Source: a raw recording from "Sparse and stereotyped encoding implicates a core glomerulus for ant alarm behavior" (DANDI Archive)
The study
The authors image odour-evoked calcium signals in the antennal lobe, the brain's first smell centre, of living clonal raider ants (Ooceraea biroi). They ask how alarm pheromones are represented across glomeruli and how alike this is between individuals.

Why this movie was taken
It is one of many recordings in which ants receive alarm pheromones, general odorants or paraffin oil (negative control). Here a worker 97-104 days into adulthood (clonal line B; ie1-DsRed, ObirOrco-QF2, 15xQUAS-GCaMP6s) received the alarm pheromone 4-methyl-3-heptanone (48%) from 2.3 to 7.3 s. GCaMP6s in olfactory sensory neuron axons brightens as calcium rises. Right antennal lobe; up is lateral, right anterior, though the picture may be rotated or mirrored. Left panel: fluorescence, dim planes brightened. Right panel: largest dF/F among planes against the first two volumes, black (0% or less) to white (+151%); falls are not shown, and tissue movement or depth drift can cause speckle, patches or bright edges. Each frame is a maximum projection of 8 of 33 planes (35-140 µm deep), so depth is lost; sideways movement was corrected, bleaching was not. 40 frames, about 1.2 s apart, 0-47.18 s; 0.385 µm per pixel.

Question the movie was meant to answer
Does fluorescence in the antennal lobe change around the odour pulse, and if so where, when and for how long?

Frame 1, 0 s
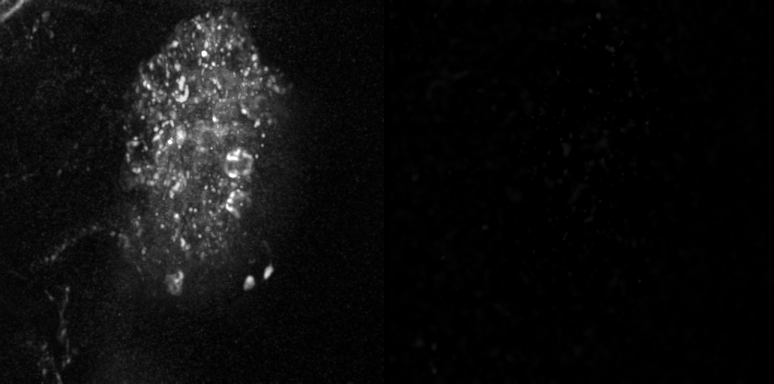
The antennal lobe is at rest, before the odour arrives. Here the axons of olfactory sensory neurons from the antenna end in glomeruli, small knots of neuropil where they contact projection neurons and local interneurons. In insects generally, axons sharing a receptor converge on the same glomerulus, so an odour's identity is carried by which glomeruli become active; clonal raider ants have about 500. Because GCaMP6s is driven through Orco, the co-receptor of odorant receptors, the signal reports calcium in these sensory axons, not in the neurons they drive.

The labelled axons form a dense oval of neuropil, grainy with bright puncta that are probably terminals or axon bundles. A few ring-like profiles at its edge look like single glomeruli with axons concentrated around the rim, though projection across depth blurs most boundaries. This brightness combines indicator level, axon density and resting calcium, so it does not by itself mark active glomeruli. The change map is almost empty, with faint scattered specks, as expected for a volume that helps define the baseline.

From 2.3 s, 4-methyl-3-heptanone will test whether this alarm signal recruits a few glomeruli or many. Spikes should open calcium channels in the terminals, brightening GCaMP6s there.

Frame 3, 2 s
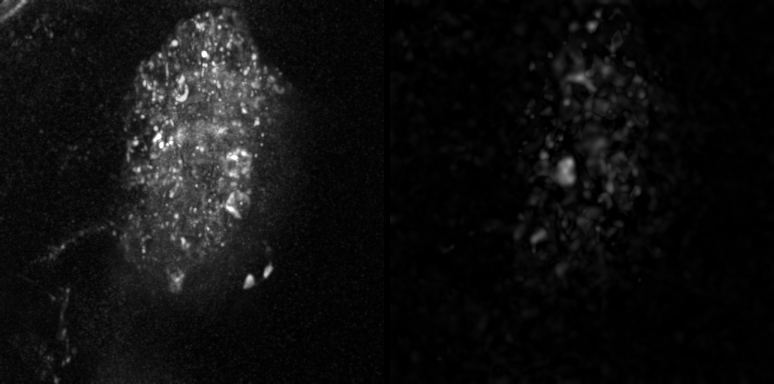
The brain has probably just moved, and nothing here yet requires the sensory axons to be firing. This volume falls at about 2.4 s, just after the valve time, when the odour has had little time to reach the antenna; the one before it was still almost flat. The strongest increase is a compact, smooth-edged patch inside the lobe, about the size of one glomerulus, with a weaker patch nearer one end. Receptor neurons sharing one tuning would produce such a patch if they fired together, but a neighbouring glomerulus sliding into the imaged planes would too.

Displacement is favoured because the whole lobe changes at once: weak mottling spreads across it, the ring-like glomerular profile has lost part of its outline and puncta have changed pattern. A second trial of the same odour in this ant shows no such patch at this time. Persistence through the pulse and decline afterwards remain the test of calcium, and a broad response cannot be claimed yet.

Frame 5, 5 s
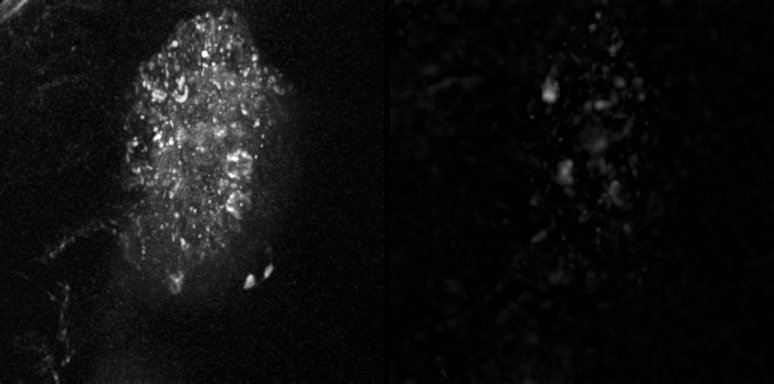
A more credible odour response is emerging about 2.5 s into the pulse: a glomerulus-sized patch near the edge of the lobe, beside the crescent-shaped profile, brightens within one volume, to become the strongest increase in the lobe. Granular axon terminals also become visible there in the fluorescence. If this is calcium, sensory neurons sharing a receptor are probably firing to 4-methyl-3-heptanone; the lag could reflect odour delivery, diffusion into the sensilla or slow recruitment. In a second trial of this odour in the same ant, the same place brightened in the same volume, which makes chance movement an unlikely cause.

The earlier central patch barely changed at about 3.6 s, then weakened along with the mottling as the ring-like glomerulus regained much of its outline. Since the odour was still on, that first signal probably came from brain displacement. A faint fibre outside the lobe has also appeared, so the tissue has not simply returned to its baseline position, and the new patch must persist too.

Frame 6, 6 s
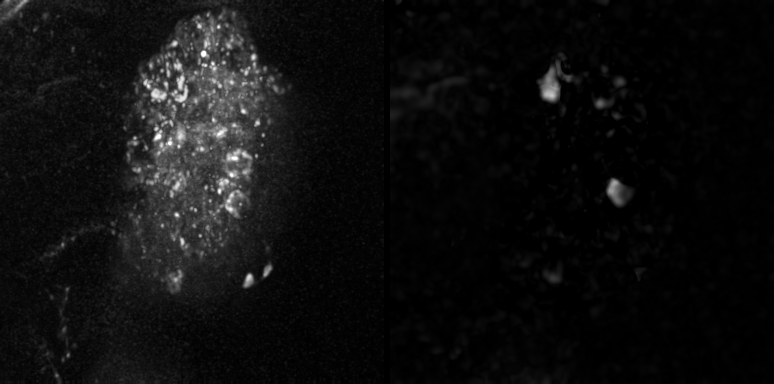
Two glomeruli now appear to be responding while 4-methyl-3-heptanone is still on. The one beside the crescent-shaped profile has held its increase into a second volume, and the signal fills more of it, as expected if its sensory axons keep firing and calcium builds up in their terminals. A second, well-bounded patch has risen sharply near the paired ring-like profiles, where there was only a weak trace a volume ago. It probably represents axons with a different receptor, recruited later or more slowly, perhaps because they are less sensitive; one volume per 1.2 s cannot fix the order precisely.

The central patch has vanished and the mottling has thinned while these two grew. That strengthens the case for local calcium entry over whole-brain movement, and makes the central signal probably displacement throughout. The thin curved edge beside the first glomerulus could be a neighbour's rim or residual movement. So far the response looks sparse.

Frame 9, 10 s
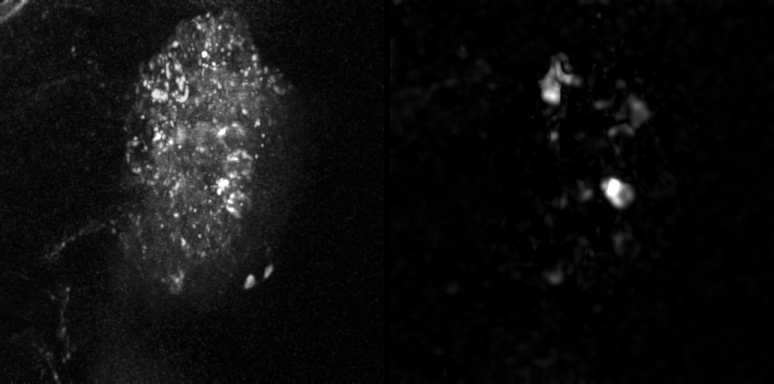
The response outlasts the odour. In the glomerulus near the paired ring-like profiles, axonal calcium first touches the top of the display range at about 7.3 s, as the valve closes, and the saturated core then triples in area by 9.7 s. Bright terminals stand out there in the fluorescence too. GCaMP6s decays slowly, but that alone should have produced some decline by now, so calcium is probably still entering, driven by lingering 4-methyl-3-heptanone or by continued firing. The glomerulus beside the crescent-shaped profile instead nears a plateau, so the two differ in time course, perhaps through receptor sensitivity.

Weaker sites join in. A patch at the opposite edge of the lobe appears after valve closure, reaching about 40%, and two fainter ones (about 20-30%) stand toward the lobe's far end. All three rise at similar times in a second trial of this odour in the same ant, as does the curved strip beside the first glomerulus, so weak, partly late recruitment is more likely than movement. A small spot on the same edge as the first glomerulus also rose abruptly at 7.3 s, but has no counterpart at this time in that trial. The fibre outside the lobe has faded, hinting at another small shift, yet both strong patches stayed put. The response is still sparse.

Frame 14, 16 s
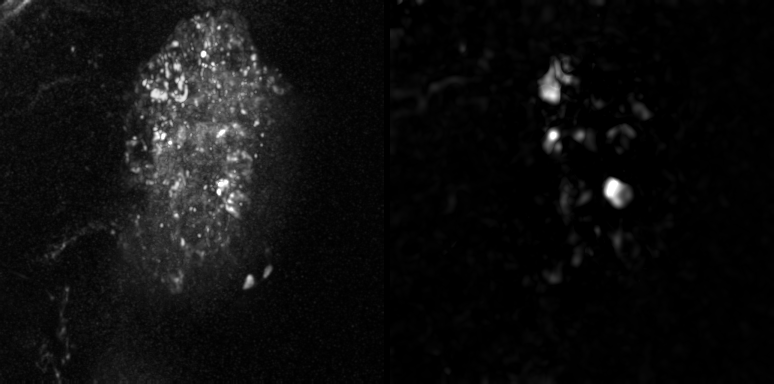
Nearly 9 s after valve closure, axonal calcium is still high in the two main responding glomeruli. The one near the paired ring-like profiles stays at the display ceiling, which could hide a slow fall; its saturated core was largest at about 12 s and has since shrunk slightly. The one beside the crescent-shaped profile has not declined at all. Clearance of GCaMP6s signal alone should be faster, so sensory axons are probably still firing, perhaps because 4-methyl-3-heptanone, given at high concentration, lingers in the airstream or sensilla.

The small spot between the first glomerulus and the lobe's middle, on the same edge, grows from about 40% to 140%. It could be late-recruited axons, but the fibre outside the lobe has returned in the change map, and one ring-like profile has lost contrast, so depth drift is at least as likely; in a second trial of this odour in the same ant the spot rose only weakly and briefly. The opposite-edge patch peaked at about 11 s, near 55%, and has mostly faded. It rises and falls at similar times in that second trial, and the same site gave the strongest response to 4-methyl-3-hexanol in this ant, so a weak, late odour response is the better reading.

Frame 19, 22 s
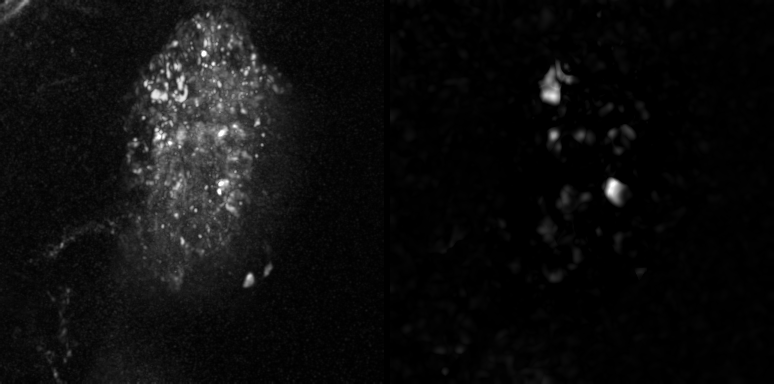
The response is now slowly decaying: axonal calcium is falling in both main glomeruli, but neither is near baseline almost 15 s after valve closure. Near the paired ring-like profiles, the saturated core shrinks toward one side of the glomerulus, and terminals dim in the fluorescence, so the earlier ceiling was probably starting to hide a real decline. Beside the crescent-shaped profile the fall is smaller, about a tenth, and the patch keeps its outline. Uncorrected bleaching may add to it. Such a slow fall suggests sensory firing tapering as residual 4-methyl-3-heptanone clears, although slow calcium removal from the terminals could contribute.

The small spot on the same edge has peaked and lost about half its strength. One-way drift would not reverse like this, so late, brief axonal activity is possible, but the fibre outside the lobe faded in the same period, and tissue moving back would explain both. The two weak patches toward the lobe's far end, present since the pulse or soon after, persist near 15-20%. Other faint patches around them flicker and shift shape, and these are not evidence of newly recruited glomeruli.

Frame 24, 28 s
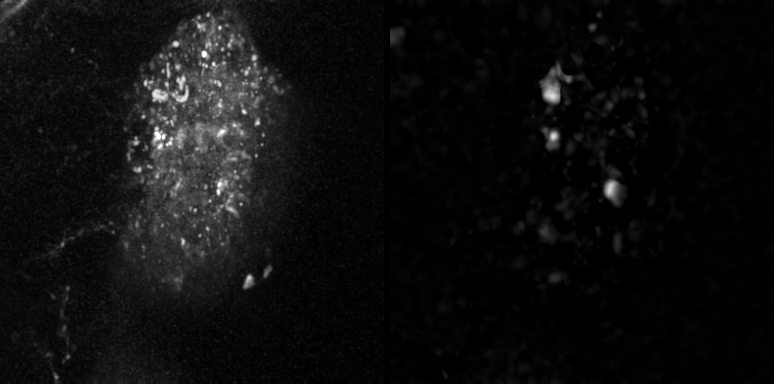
Axonal calcium keeps draining slowly from the two main glomeruli, and both remain clearly above baseline about 21 s after valve closure. The glomerulus near the paired ring-like profiles has come off the display ceiling, so its decline can now be seen directly; what remains is strongest along one side, perhaps where terminals are densest or still most active. The glomerulus beside the crescent-shaped profile falls less: the two matched at about 24 s and it is now slightly the stronger. This fits waning receptor drive from residual 4-methyl-3-heptanone plus slow calcium clearance, at different rates in the two, with bleaching possibly contributing.

The small same-edge spot brightens again from about 24 s, peaks around 25-27 s, then eases. Fresh axonal firing is possible, but the rise coincides with new speckle across the neighbouring lobe, a change at tissue outside it and altered puncta, all signs of a depth shift. Repeated displacement explains the spot at least as well. No new glomerulus is convincingly recruited.

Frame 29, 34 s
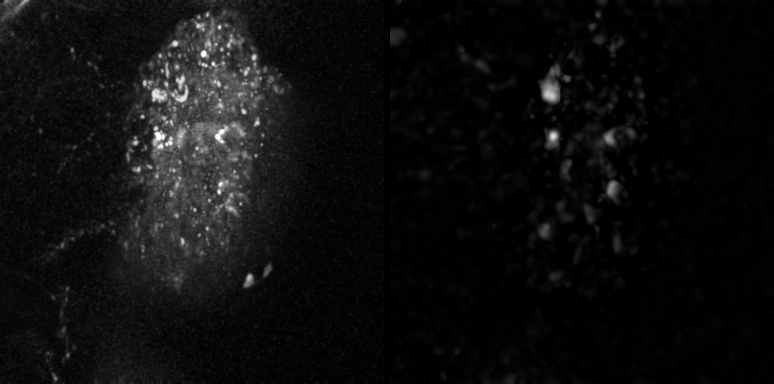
Axonal calcium is still draining from the glomerulus near the paired ring-like profiles, now well below its level at 28 s, while the one beside the crescent-shaped profile falls only slightly. The gap between them has therefore widened: the glomerulus that rose highest now holds little more than half the increase of the other. Different decay rates fit receptors of different sensitivity losing drive as residual 4-methyl-3-heptanone clears, or terminals that remove calcium at different speeds. Even so, almost 27 s after valve closure, neither has returned to baseline.

The brain has probably shifted in depth again. Mottling spreads across the lobe at about 29 s and partly fades. It includes a weak patch at the same place as the central one at 2-4 s, and the overall pattern resembles that early displacement. From 30 s a curved rim with a dark centre builds up as bright puncta appear there in the fluorescence. That looks more like a glomerulus's edge entering the imaged planes than late recruitment, although spontaneous firing is possible. The small same-edge spot brightens once more as faint fibres appear outside the lobe, further favouring displacement.

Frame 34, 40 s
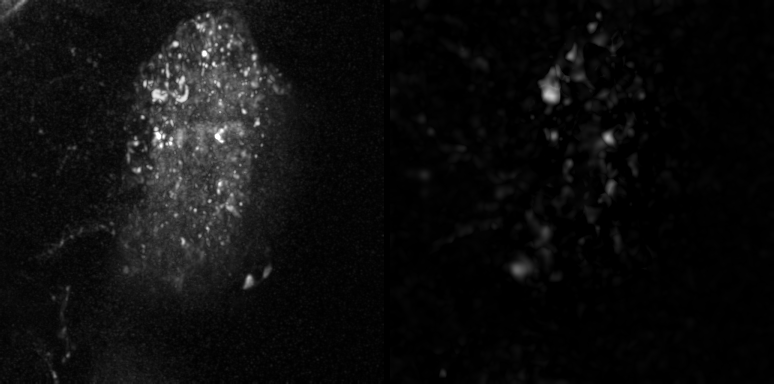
Sensory-axon calcium is settling into one lasting response. The glomerulus beside the crescent-shaped profile is almost unchanged about 33 s after valve closure, while the one near the paired ring-like profiles keeps fading and is now only a weak remnant. Both share the same airstream and the same bleaching light, so their divergence probably reflects receptor or terminal properties: a sensitive receptor still driven by traces of 4-methyl-3-heptanone, or slower calcium clearance. Some of the steady signal could still be a depth offset.

The brain probably shifted again, because mottling thickens across the lobe at about 36-38 s and then thins. The small same-edge spot loses most of its strength, and the curved rim shrinks to a compact remnant on one side. A blurred patch then appears at about 39 s at the lobe's far end and strengthens. Delayed firing there is possible, but the fibre outside the lobe returns to the change map with it, so I favour displacement.

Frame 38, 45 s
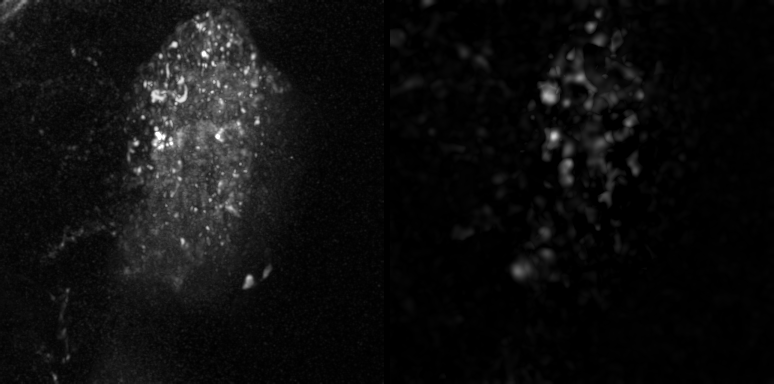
The glomerulus beside the crescent-shaped profile dims by about a quarter between 40 and 45 s, yet its increase is still clear 38 s after valve closure. The dimming is not smooth: it dips at 42 s, recovers at 44 s and dips again, and in both dips the brightest terminals lie at a slightly different place, so brain displacement probably accounts for part of it. The rest may be sensory axons losing drive from residual 4-methyl-3-heptanone, or slowly clearing calcium. The remnant of the other main response can no longer be separated confidently from the surrounding mottling.

Most of the new increase also looks like displacement. At about 42 s the small same-edge spot flares over a cluster of bright puncta, becoming the strongest point in the lobe, just as a different fibre appears outside the lobe in both fluorescence and change map. The fibre then fades while the spot eases only a little, so some spontaneous firing cannot be excluded. The curved strip beside the first glomerulus now branches around dark, rounded areas, as it did during the shift at 2-4 s, so although odour may have driven part of it earlier, this form is probably displacement. The far-end patch merely persists, consistent with a lasting depth offset.

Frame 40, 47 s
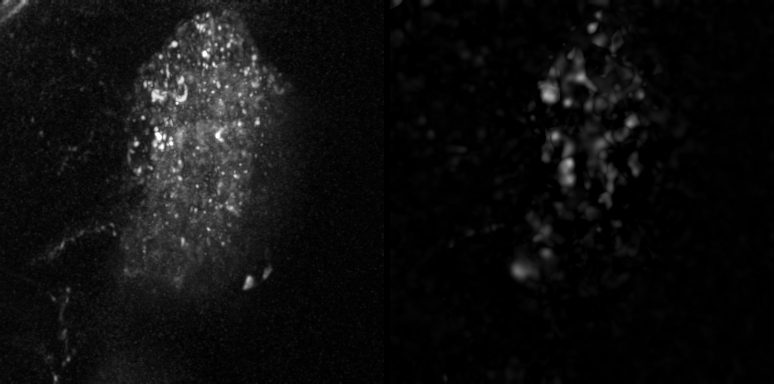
Sensory axons in the glomerulus beside the crescent-shaped profile still hold raised calcium as the recording ends, about 40 s after valve closure, at roughly 60% of its peak and with almost no change since 45 s. Weak receptor drive from residual 4-methyl-3-heptanone or slow calcium clearance could sustain it. Depth shifts blur its level here, but a steadier second trial of this odour in the same ant ends with a similar increase, so an offset is unlikely to explain the tail.

Elsewhere, displacement remains the likelier cause. The small same-edge spot dims over two volumes while a two-lobed patch just deeper in the lobe strengthens. That patch lies where the central patch stood at 2-4 s, and the mottling around it resembles the mottling then, so the brain has probably returned to a similar offset. A beaded fibre outside the lobe enters the change map in the same volumes.

Overall, the response is sparse: two glomeruli rose strongly during the pulse and long outlasted it, one peaking high and fading, the other lower but more persistent, with a few weak sites besides. Recurrence across two trials ties them to odour delivery, but without paraffin oil given to this ant the cause of the whole tail is not established.

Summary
Olfactory sensory axons carry odour signals from the antenna into glomeruli, where firing admits calcium and brightens GCaMP6s. At rest (0 s) the change map is nearly empty. 4-Methyl-3-heptanone is given from 2.3 s; the first central patch (2-4 s) vanishes while the odour is still on, is absent from a second trial in the same ant and returns late during other depth shifts, so it was probably brain displacement. At about 5 s a glomerulus beside the crescent-shaped profile brightens, and by 6 s a second responds near the paired ring-like profiles. The second reaches the display ceiling at about 7.3 s, as the valve closes, and stays there until about 23 s. It matches the first at about 24 s, is clearly the weaker by 34 s, and later merges with mottling. The first declines far more slowly and is still near 60% of its peak at 47 s. A few weaker sites, such as a patch at the opposite edge from about 8.5 s, also recur in the second trial. Prolonged firing to residual odour, or slow calcium clearance, could sustain the tails. From about 29 s, repeated depth shifts probably create most of the new patches.

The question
Yes, fluorescence changes around the pulse. Two glomerulus-sized regions, at the lobe's edge beside the crescent-shaped profile and near the paired ring-like profiles, rise during the odour (5 and 6 s), and both outlast it: one is strong at 22 s and reduced at 34 s, the other still visible at 47 s. In a second trial of this odour in the same ant, both rose in the same volumes, in the same order, and decayed similarly; paraffin oil in another ant gave no comparable patch. Where and when they begin is therefore clear, to within one 1.2 s volume. Sparse responses also fit earlier work, where 4-methyl-3-heptanone activated a median of two glomeruli in two-month-old ants (PMC11265976). Duration is less certain: drift, bleaching and the display ceiling blur the decay, and one response outlasts the recording. Falls are hidden, projection could merge neighbouring glomeruli, and paraffin oil was not checked in this ant.

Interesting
1. The two glomeruli decay differently: the higher peak fades first, falling to half by about 28 s, while the other never reaches half. Their receptors may differ in sensitivity, or their terminals in calcium clearance. Confidence in the divergence is high, since it recurs in the second trial; confidence in its cause is low. A concentration series with measured odour clearance would test it.

2. A weak patch at the opposite edge rises only after valve closure, peaks near 55% at about 11 s and fades by 20 s. It recurs in the second trial, and the same site was the strongest responder to 4-methyl-3-hexanol in this ant, so its receptor may prefer the alcohol and respond weakly to the ketone. Confidence is moderate, as projection could merge two glomeruli; comparing both odours plane by plane would test it.

3. The paired ring-like profiles, distinct at 0 s, dim by roughly a third to a half by 47 s. The second trial began near the same brightness and repeated the fade, so permanent bleaching cannot be the main cause. Patchy dimming also occurs with paraffin oil in another ant, which favours depth drift within each recording; suppressed resting calcium is possible but confidence is very low. Signed dF/F with paraffin oil in the same ant would test it.

